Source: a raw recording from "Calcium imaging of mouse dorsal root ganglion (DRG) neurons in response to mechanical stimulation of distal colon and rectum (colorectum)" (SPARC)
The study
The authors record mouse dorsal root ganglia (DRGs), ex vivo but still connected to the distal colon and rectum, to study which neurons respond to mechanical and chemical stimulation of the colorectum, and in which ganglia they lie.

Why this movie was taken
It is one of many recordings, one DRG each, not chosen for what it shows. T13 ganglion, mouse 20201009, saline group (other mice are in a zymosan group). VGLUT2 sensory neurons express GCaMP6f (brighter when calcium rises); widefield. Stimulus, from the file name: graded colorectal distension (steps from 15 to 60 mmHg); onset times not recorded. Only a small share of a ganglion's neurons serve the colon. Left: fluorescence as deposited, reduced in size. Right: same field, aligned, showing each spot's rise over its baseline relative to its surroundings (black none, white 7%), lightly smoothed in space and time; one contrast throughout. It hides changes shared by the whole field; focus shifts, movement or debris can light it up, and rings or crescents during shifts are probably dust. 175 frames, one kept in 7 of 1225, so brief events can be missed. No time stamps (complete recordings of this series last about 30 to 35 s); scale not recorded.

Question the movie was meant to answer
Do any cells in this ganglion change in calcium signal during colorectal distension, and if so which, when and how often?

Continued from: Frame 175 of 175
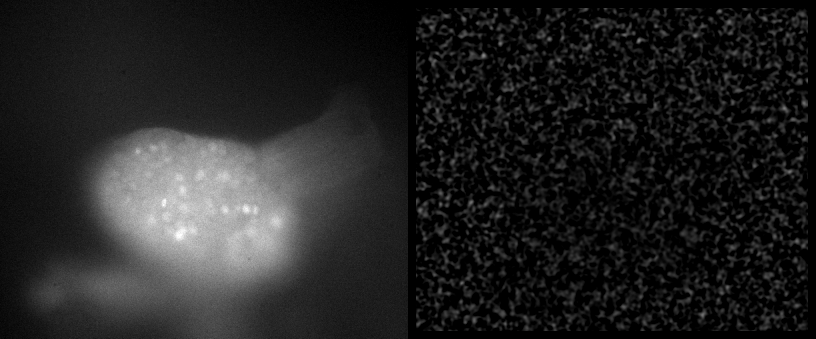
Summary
Each sensory neuron in the T13 ganglion can carry spikes from its peripheral ending past its soma, where calcium entry brightens GCaMP6f. A stretched colon should therefore light up only the few somata wired to it. Times here assume a 30 to 35 s recording.

The ganglion was quiet for about the first 5 s. One moderately bright soma, in the half nearer the nerve or root, then rose to nearly 4% above its starting level relative to the surrounding tissue, near 7 to 8 s (frame 41). It fell only partway and stayed raised, with further crests near 12 to 14 s (about frame 69) and 15 to 17 s (about frame 84), and returned to baseline at about 18 to 21 s (frame 104). After a pause of a little over 4 s, a second, shorter response of about 3% ran from about 22 to 29 s at the widest timing limits (frames 128 to 145, about 3 s long). Silence followed to the end. This suits a neuron that fires slowly and unevenly for many seconds, pauses, and fires briefly again. The other in-focus somata showed no clear change of their own, except for a doubtful small bright one; most dimmed by about 6% with the whole ganglion.

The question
The movie answers this partly. One soma probably changes, twice: a long response around frames 28 to 103, with crests near 41, 69 and 84, and a short one around frames 128 to 145. Frames 36 and 41 show the first crest, 70 and 85 the later ones, and 135 the second response. Between the crests the soma stays at about half its peak or more, so they are not separate transients. A small bright soma lights up faintly near frames 48, 63 to 70 and 99 to 115; it has sharp edges, and the last of these begins as the ganglion moves, so I do not count it. A diffuse patch at frames 119 to 124 may be a deeper neuron, but is too weak to count. Because pressure times are missing, the movie cannot show whether distension caused these changes. They are too small to see by eye in raw fluorescence, though they are measurable there after alignment. Brief events may be missed. Movement is not fully excluded, because the ganglion shifts near frames 65, 73, 105 and 130; however, the first response began without a large shift and the second just before one.

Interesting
1. The candidate's first response is long and its crests do not grow, and its second is shorter and slightly lower. In published recordings from lumbosacral ganglia, distension was given as 5 s steps, and low-threshold muscular afferents responded at every pressure (PMC6513768). In an L6 recording from this dataset, two nearby cells rise in growing bouts about 30 kept frames apart. The candidate shows no such staircase, so it could be an adapting afferent, one driven by gut contractions, or a spontaneous firer. I am moderately sure of the pattern and unsure of its cause. Synchronised pressure recording, repeated distensions and an undistended control would test this.

2. The diffuse patch at frames 119 to 124 lies almost exactly where a recording of another layer of this ganglion has its one clear responder, which rises about 4 to 5%. A focal plane may therefore miss neurons that respond above or below it, so few responders here need not mean few in the ganglion. My confidence that the patch is that neuron is low to moderate. Recording several depths during the same distension would test it.

3. The small bright soma and the candidate are raised together around frames 63 to 70. Shared input, or the cross-excitation between neurons known in DRGs (reviewed in PMC4602093), could do this; so could slight movement, since the ganglion shifts at frame 65 and partly back at 73. My confidence is low. Full-rate traces with motion correction, then gap-junction block if the coincidence recurs, would test it.

